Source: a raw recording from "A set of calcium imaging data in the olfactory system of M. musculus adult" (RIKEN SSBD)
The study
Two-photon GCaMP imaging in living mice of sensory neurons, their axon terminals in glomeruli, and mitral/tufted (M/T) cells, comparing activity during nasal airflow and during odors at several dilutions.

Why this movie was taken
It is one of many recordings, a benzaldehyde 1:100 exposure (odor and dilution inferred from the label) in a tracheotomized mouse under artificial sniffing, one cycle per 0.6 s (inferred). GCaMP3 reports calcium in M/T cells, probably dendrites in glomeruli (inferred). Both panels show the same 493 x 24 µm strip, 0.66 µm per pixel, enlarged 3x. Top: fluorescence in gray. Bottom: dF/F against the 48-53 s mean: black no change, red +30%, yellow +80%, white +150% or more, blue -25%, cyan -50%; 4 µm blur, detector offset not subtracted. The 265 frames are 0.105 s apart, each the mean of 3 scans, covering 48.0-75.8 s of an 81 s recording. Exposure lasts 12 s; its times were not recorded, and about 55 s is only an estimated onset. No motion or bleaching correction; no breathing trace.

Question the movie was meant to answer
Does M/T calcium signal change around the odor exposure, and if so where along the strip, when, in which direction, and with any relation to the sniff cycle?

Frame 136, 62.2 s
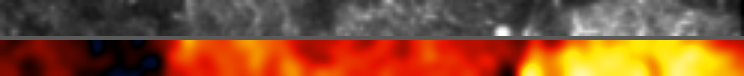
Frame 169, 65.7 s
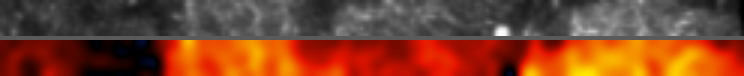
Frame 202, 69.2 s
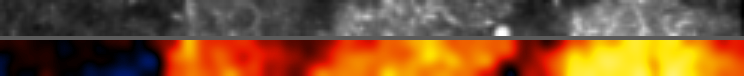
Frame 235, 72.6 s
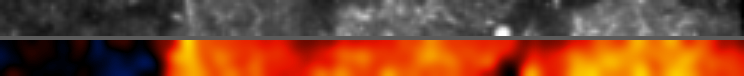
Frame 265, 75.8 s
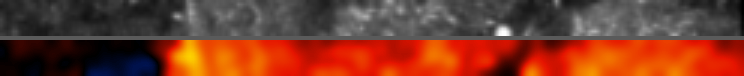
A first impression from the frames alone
Post-odor loss of signal is concentrated next to the central glomerulus, and the neighbours recover as its off-response fades. At 67.8-69.4 s the lowest part of the third glomerulus and adjoining strip is the side facing the central tuft, while its outer edge stays among the most active parts. On the other flank the process beside the bright body nearly disappears. From 69 to 75.8 s the central tuft declines (about 54 to 34%) while the third rises (about 25-33 to 44%) and the process revives (about 20 to 45%). Inference: the off-active glomerulus may inhibit its neighbours over tens of micrometres through periglomerular or short-axon cells. Alternatively, these compartments lost odor drive at offset and later regained airflow drive independently.

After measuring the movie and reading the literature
Dimming beside an off-responding glomerulus, cause open
When an odor ends, one patch of a mouse smell-centre strip brightens while two places beside it dim and then partly brighten again in all four trials of one field of view, but the dimming is not greatest nearest the patch and one neighbour revives before the patch fades, so silencing by the patch is neither shown nor excluded.

The test that would settle the cause is missing: no trial lacks the central off-response, and nothing was blocked. What follows concerns one field of view, one odor, four trials.

Seen: when benzaldehyde ends, at about 67 s, the central tuft of mitral/tufted dendrites brightens while the facing side of the third glomerulus and a small process on the other side dim and then partly recover, in 4 of 4 trials. In the main trial the tuft goes 23 -> 53 -> 35%, the inner flank 37 -> 18 -> 33% and the process 48 -> 17 -> 43%. The outer edge is spared in only 2 of 4.

Could processing have made it? Sideways drift did not: the process dims and returns in raw gray with <0.4 um spot shift. The three-scan average still samples each 0.6 s sniff about six times. The 4 um blur and glow from the tuft can hide a dip in the adjoining strip, a focus change remains possible, and the excerpt ends at 75.8 s, before recovery is complete.

Local inhibition by the tuft predicts most loss nearest to it. In the third glomerulus and strip loss peaks 29-53 um away in 4 of 4, and the far left, about 200 um away, loses its odor signal too. There, loss follows the earlier odor response (rho -0.84 to -0.95), beyond a shift null in 3 of 4. But this rule fails on the right side and over the whole strip, 0 of 4, so it is not general. Inhibition also predicts that recovery waits for the tuft. The process revives with the tuft still near peak in 3 of 4. The inner flank does not: its recovery mirrors the tuft's decline (r -0.87 to -0.97), as inhibition, or any two slow drifts, would give. Its fall is faster than at the far left in 2 of 4, and tuft and flank change within 0.2 s of each other.

The process's sniff-locked signal shifts by 156-180 deg after offset, 4 of 4, and by 136-171 deg with local background removed. A new input is one inference; but the right glomerulus also shifts, by about 100 deg, so part may be shared timing.

I favour ended odor drive with separate recovery, at about 50%, over inhibition by the tuft (20%) or release of the tuft (15%). Offset responses near glomeruli are known (PMC3578271), and suppressed mitral/tufted signals mostly accompany reduced glutamate (PMC8059884). Imaging sensory axon terminals in the same places, and blocking GABA receptors at offset, would decide.

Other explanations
1. Central off-response inhibits its neighbours (first reader), about 20%. For: opposite slow trends 4 of 4, near-simultaneous start, faster inner-flank fall in 2 of 4, residual distance term 3 of 4. Against: loss not nearest 0 of 4, loss at about 200 um 4 of 4, process revival with the tuft at peak 3 of 4; trial size of central rise does not go with bigger dip (r +0.75 inner flank, 0.00 process; inhibition predicts negative; n=4, too few to decide).

2. Reverse direction: odor-driven neighbours inhibit the tuft and its off-response is release, about 15%. For: simultaneous change; tuft sniff modulation falls from 5-6% to about 1% while its mean rises, 4 of 4. Against: no lead of the neighbours resolved; the tuft rises slowly while odor is still on.

3. The inner flank is a separate odor-tuned compartment beside an outer one with other tuning, about 10% as a distinct account and compatible with the best explanation. Early maps peak at x about 255 and 288, late at x about 190.

4. Optical mixing, focus or motion, about 5% for the dip; likely for the strip's apparent lack of dip. Against: raw-gray change with <0.4 um shift, 4 of 4.

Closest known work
Nearest: PMC3578271 (opened): two-photon imaging of mouse juxtaglomerular neurons; reports neurons excited by odor offset, and inhibited ones. Same: offset responses around glomeruli. Differs: cell bodies of juxtaglomerular neurons, no dip and revival of M/T neighbours in the passages read. Left as new: only the repeatable pairing of a central off-response with dip and revival of two neighbours, and the process's phase shift, in one field.

PMC8059884 (opened): glutamate and calcium in M/T dendrites; suppressive calcium responses nearly always accompanied by glutamate suppression, so little evidence for lateral inhibition. Same question of input loss; differs in short odor and no neighbour dip at offset.

PMC6367436 (opened): optogenetic mapping; strong lateral inhibition scarce and not distance-ordered within 1 mm. Because it is not distance-ordered, my missing distance gradient does not rule out inhibition of that kind.

PMC11908152 (opened): M/T glomeruli excited and suppressed in the same fields; concentration series, no offset result in passages read.

PMC3610170 (opened): apparent offset responses in awake mice can follow sniff bursts; here sniffing is artificial.

PMC4219419 (opened): no match for offset words. PMC6597857 (not opened; abstract): artificial inhalation and cell-type dynamics.

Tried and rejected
- Distance as the main predictor: no. Odor response as a general predictor: holds in G3 plus strip only, fails on the right and overall; my earlier wider claim is withdrawn.
- Trial covariation of central rise and dip: not in the predicted direction, n=4. Detrended tuft-neighbour correlation in recovery: inconsistent sign.
- Half-change timing put the inner flank 0.2-0.4 s ahead of the tuft, but departure times show no lead, so it is not used.
- Lateral motion as cause: not supported.
- Background glow as cause of the process's phase shift: it survives local subtraction 4 of 4, though the background shifts too.
- Sniff frequencies fitted per window drifted, so a fixed clock was used. Source paper: not found.

